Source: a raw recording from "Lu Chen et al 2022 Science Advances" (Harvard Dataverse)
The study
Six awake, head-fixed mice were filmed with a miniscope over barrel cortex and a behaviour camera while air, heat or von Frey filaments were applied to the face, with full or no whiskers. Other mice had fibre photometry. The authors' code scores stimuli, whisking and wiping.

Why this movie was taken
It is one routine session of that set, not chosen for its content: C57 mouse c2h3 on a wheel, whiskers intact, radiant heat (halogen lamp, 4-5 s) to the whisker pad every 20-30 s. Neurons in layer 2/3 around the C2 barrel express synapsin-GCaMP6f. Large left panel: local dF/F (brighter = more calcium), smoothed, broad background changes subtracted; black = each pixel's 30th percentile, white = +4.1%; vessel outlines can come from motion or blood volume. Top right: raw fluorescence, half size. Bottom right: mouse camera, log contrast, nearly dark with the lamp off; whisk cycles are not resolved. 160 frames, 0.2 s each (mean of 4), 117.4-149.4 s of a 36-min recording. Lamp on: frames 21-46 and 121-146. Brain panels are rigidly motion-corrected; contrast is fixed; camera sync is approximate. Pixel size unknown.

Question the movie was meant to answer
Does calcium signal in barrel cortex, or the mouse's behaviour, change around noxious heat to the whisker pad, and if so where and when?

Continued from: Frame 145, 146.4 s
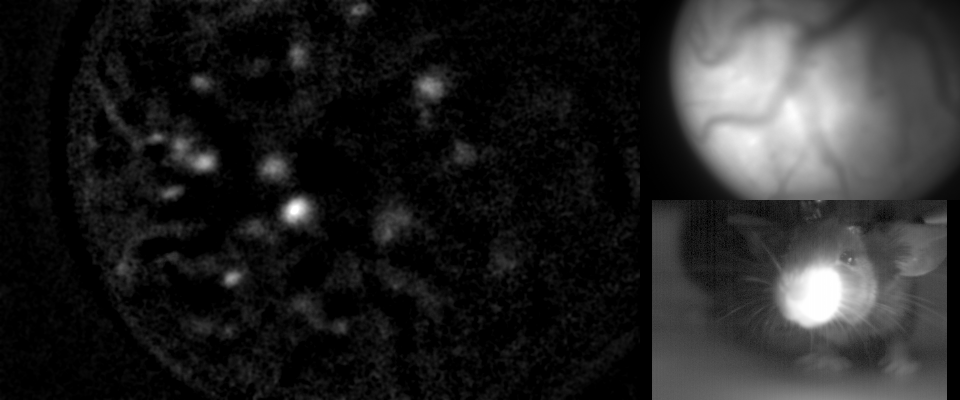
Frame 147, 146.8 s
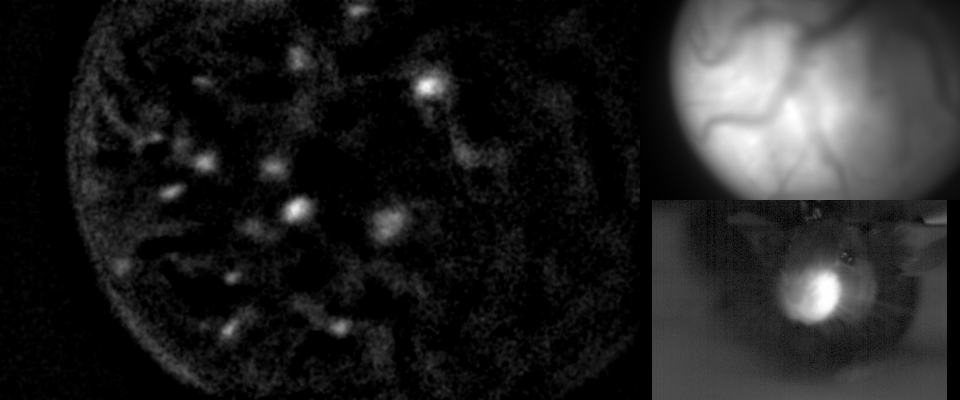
The mouse lifts both forepaws off the wheel as the lamp fades, while the broad cortical rise continues and layer 2/3 activity shifts between groups. At 146.6 s one paw is just below the snout and the other is raised beside it. Low, displaced paw outlines in the same averaged frame mean the paws moved up or down within 0.2 s. By 146.8 s both raised paws are gone and one faint paw is low again. No paw crosses the snout and no stroke is resolved, unlike the sustained wiping, paws over the snout, that this mouse shows in another session. The lift therefore fits the first stride of a stepping bout or an escape movement, though a single brief wipe attempt cannot be excluded.

Raw fluorescence is now about 8% above 145.4 s across the field. Within it, the upper group bordering the dimmer side climbs further, and a diffuse group nearby and two lower spots also strengthen, implying new spiking. Other patches fade, so compact recruitment stays selective. The upper group and the broad rise both began before the lift, so the lift did not start them, but heat, arousal or movement could all sustain these gains. The broadening rim glow suggests slight brain motion.

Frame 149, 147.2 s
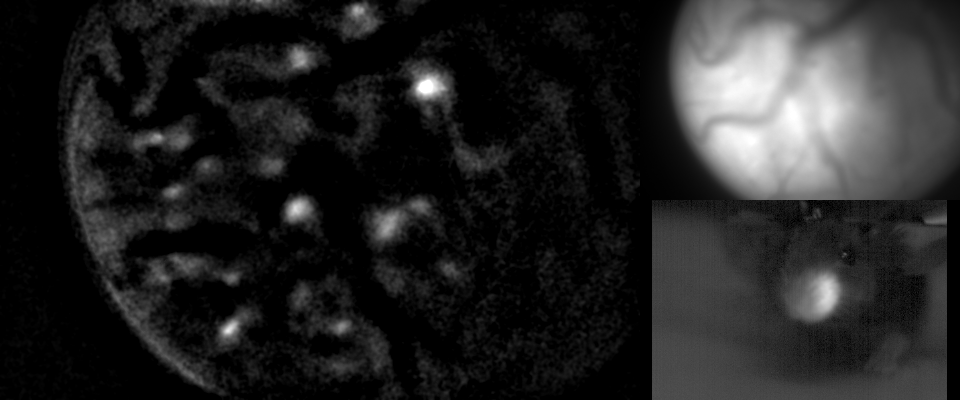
The mouse goes from lifting its paws to a broader body movement, and the whole imaged cortex is about 10% brighter than at 145.4 s. Its body outline shifts at 147.0 s and again by 147.2 s, when a pale shape, probably a paw, appears low beside the body. No paw is seen at the snout, so this looks like stepping on the wheel rather than wiping, though dim light could hide a fast stroke. In other head-fixed mice, about a third of layer 2/3 barrel-cortex neurons raise their activity at running onset (PMC6565743), so movement and arousal now compete strongly with lingering heat.

Selective neurons stay active within the broad rise. The upper group bordering the dimmer side reaches the display limit, and a neighbour emerges beside the broad group below it. Two groups near the upper window edge also strengthen, while the central group slowly weakens and others fade.

Dark vessel bands appear because tissue between them keeps brightening while the vessels have stopped doing so. The window rim doubles, but residual brain motion is no more than about a pixel, too small to make bands this wide. Part of the tissue glow is therefore a real rise in fluorescence, whether from calcium or from optics.

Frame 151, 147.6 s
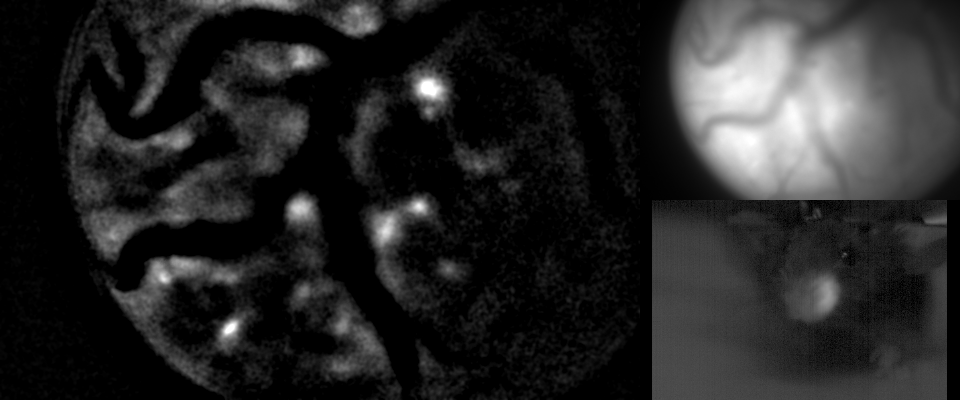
The cortex's vessels now darken in their own right, while a few layer 2/3 groups stay active and the mouse keeps stepping. From 147.0 to 147.6 s raw fluorescence over the large vessels falls by about 5%, whereas the tissue between them drops only about 1% and stays well above its level before the movement. Background subtraction exaggerates that difference into continuous dark bands and glowing tissue. A vessel-centred loss about a second after the first paw movement fits more blood absorbing light: locomotion dilates cortical arteries in awake mice (PMC7556878). A focus shift could look similar.

The tissue glow should not be read as calcium alone, because mice carrying plain GFP also show fluorescence changes at locomotion onset (PMC12119086). Compact sites are safer. The upper group bordering the dimmer side remains at the display limit, the central group holds, and the neighbour of the broad group brightens and sharpens, so some neurons probably keep spiking. Several small spots near the window edge fade into the glow, leaving their decay uncertain.

The mouse's low pale paw shape vanishes at 147.4 s and returns at 147.6 s as its body outline shifts, which suggests stepping more than wiping.

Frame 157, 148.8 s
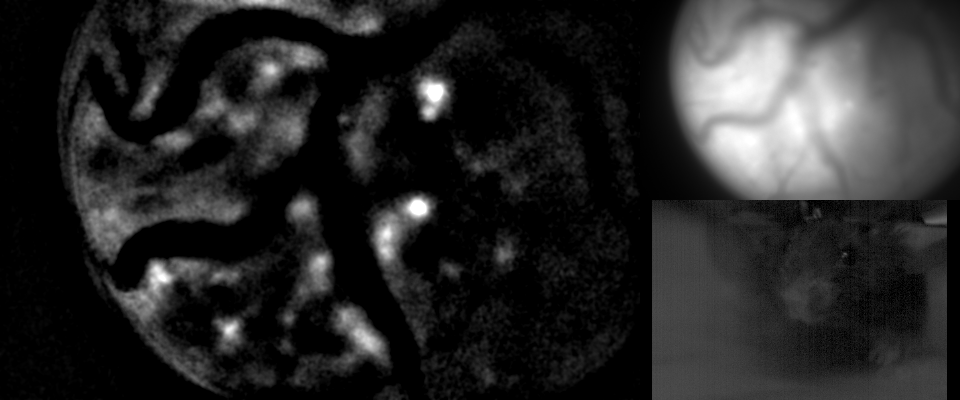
Layer 2/3 keeps handing activity to new neurons after the heat, while the vessel darkening bottoms out and begins to reverse. Raw vessel signal is lowest at 148.0-148.2 s, about 7% below its 147.0 s peak, and has regained more than half of that by 148.8 s, although the local panel still shows broad dark bands. A dip and recovery within two seconds fits a transient blood-volume increase, though a passing focus shift remains possible. Meanwhile tissue fluorescence climbs to a new high, so the broad brightening outlasts the vessel change.

The bright neighbour of the broad group reaches the display limit by about 148.0 s and stays there. It also stands out in raw fluorescence, so background subtraction did not create it. The elongated lower group strengthens until about 148.8 s. A compact spot on the dimmer side appears at 148.2 s, peaks at 148.6 s and is already weakening, while another below the central group keeps rising as the central group fades. These separate time courses favour selective firing over a shared focus change.

The mouse's body outline keeps shifting and a paw comes and goes low beside it, fitting continued stepping, with no visible wipe. Lamp glare fades from the snout, but skin may still be warm, so this late activity cannot be called heat-specific.

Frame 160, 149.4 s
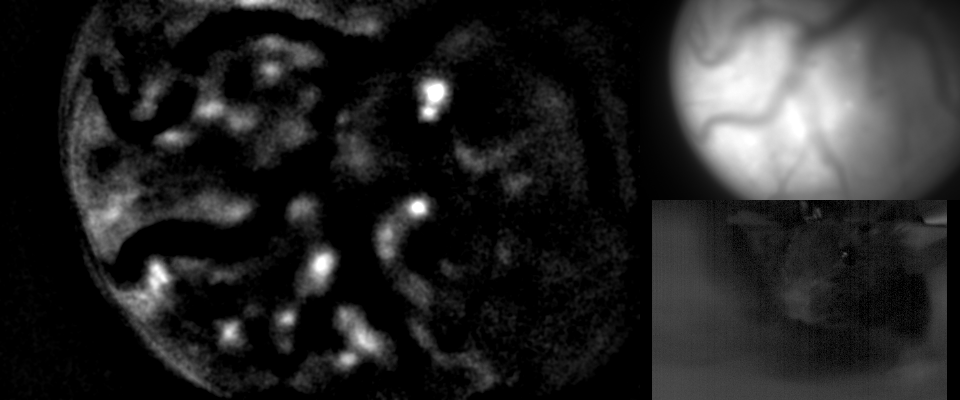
Layer 2/3 neurons stay selectively active and the cortex reaches its brightest level of the movie, about 3 s after the lamp began to dim. Raw fluorescence is now about 12% above 145.4 s, on the dimmer side too, and the vessels have regained their 147.0 s brightness. The dark bands narrow and the local glow between vessels recedes because vessel and tissue are converging again, which fits blood volume returning toward baseline while a broad movement- or arousal-linked signal continues; slow refocusing could look similar.

The group below the central one climbs to the display limit by 149.2-149.4 s, and small spots beside the elongated lower group brighten, implying new spiking. The upper group's smaller partner also strengthens. The broad group and the dimmer-side spot fade.

The mouse's low paw disappears at 149.0 s and returns at 149.2 s while its body outline shifts, probably stepping on the wheel; no wipe is visible.

Across both trials, neurons change around heat, but turnover before the lamp and movement during and after it prevent calling any group heat-specific. Whiskers move in both heatings; only the second ends with a forepaw lift, sustained body movement and a field-wide brightening far larger than any earlier in the movie.

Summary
In the general pathway, trigeminal afferents carry touch and heat from the face through brainstem and thalamus to barrel cortex, where whisking and arousal also shape firing. Here GCaMP6f shows sparse layer 2/3 groups trading activity even before heat (117.4-121.2 s). Around the first heating (about 121.2-126.5 s), a few sites rose almost with the lamp and more from about 1 s. Two dominated from about 124.2 s, then declined to 130.5 s, while the mouse moved its whiskers but kept its paws down. Two neighbouring patches fired together without heat (133.1-134.5 s), and most activity sank into a lull by 137.9 s.

A new burst, accompanied by facial movement, began before the second lamp glow at 141.3 s and ran down during heating. A partly different set strengthened late (144.6-146.4 s). Raw fluorescence then climbed across the whole field from about 145.6 s, reaching about 10% above its earlier level by 147.2 s. The mouse's forepaws blurred at 146.4 s, lifted at 146.6 s, and stepping-like body movement followed. Vessels darkened at 147.0-148.2 s and recovered by 149.4 s, consistent with a transient blood-volume increase or a focus shift, while tissue and selected groups stayed bright.

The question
The movie answers this partly. Layer 2/3 signal changes around heat in scattered compact groups, mainly in the brighter half of the window, about 1-5 s after lamp onset (122.4-125.9 s; 144.6-146.4 s), and the whole field brightens at the end of the second heating. The movie does not show that heat causes these changes. Comparable compact activity arises without heat (133.9, 138.5, 140.9 s), as do field-wide swells of about 4% (130.5, 140.5 s), and a site close to one dominant group at 125.9 s was already bright at 117.4 s. Behaviour changes in both heatings: whisker movement at 121.8-122.2, 123.4-123.6 and 125.0-125.7 s, and again from 142.8 s, although whisking with the lamp off is hidden. Only the second adds a forepaw lift (146.6 s) and sustained stepping; no wipe is visible. Two trials, overlapping movement and approximate camera sync prevent attribution.

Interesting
1. The two heatings end with different dominant groups. The activity maps of 122.4-126.3 s and 144.4-146.2 s are essentially uncorrelated (r about 0.02), and the central group that leads the second was already active in the burst before the lamp. Layer 2/3 may represent heat variably, or mainly reflect behavioural state. The difference is clear; its meaning is not. Extracting cells and comparing their reliability across all heat trials and matched no-heat periods would test this.

2. Scattered groups brighten together by 140.9 s, before lamp light is visible and after the whisker pad starts moving at 138.1 s. Facial movement with arousal is a likely explanation; a spontaneous network event or anticipation of regularly spaced heat is also possible. The order is fairly secure; anticipation is speculative. Randomised intervals and sham trials, with pupil and fast whisker tracking, could separate these.

3. The movement bout brings two signals with different time courses. A field-wide brightening starts around 145.6 s, slightly before the paws move, and keeps growing to 149.4 s, while vessels darken for about a second and recover. The first may be broad neural activity with movement or arousal, the second a blood-volume increase. Confidence is moderate, because refocusing could mimic either and local background subtraction hides the first. Imaging at a haemoglobin-sensitive, calcium-independent wavelength during spontaneous and heat-evoked movements would test this.

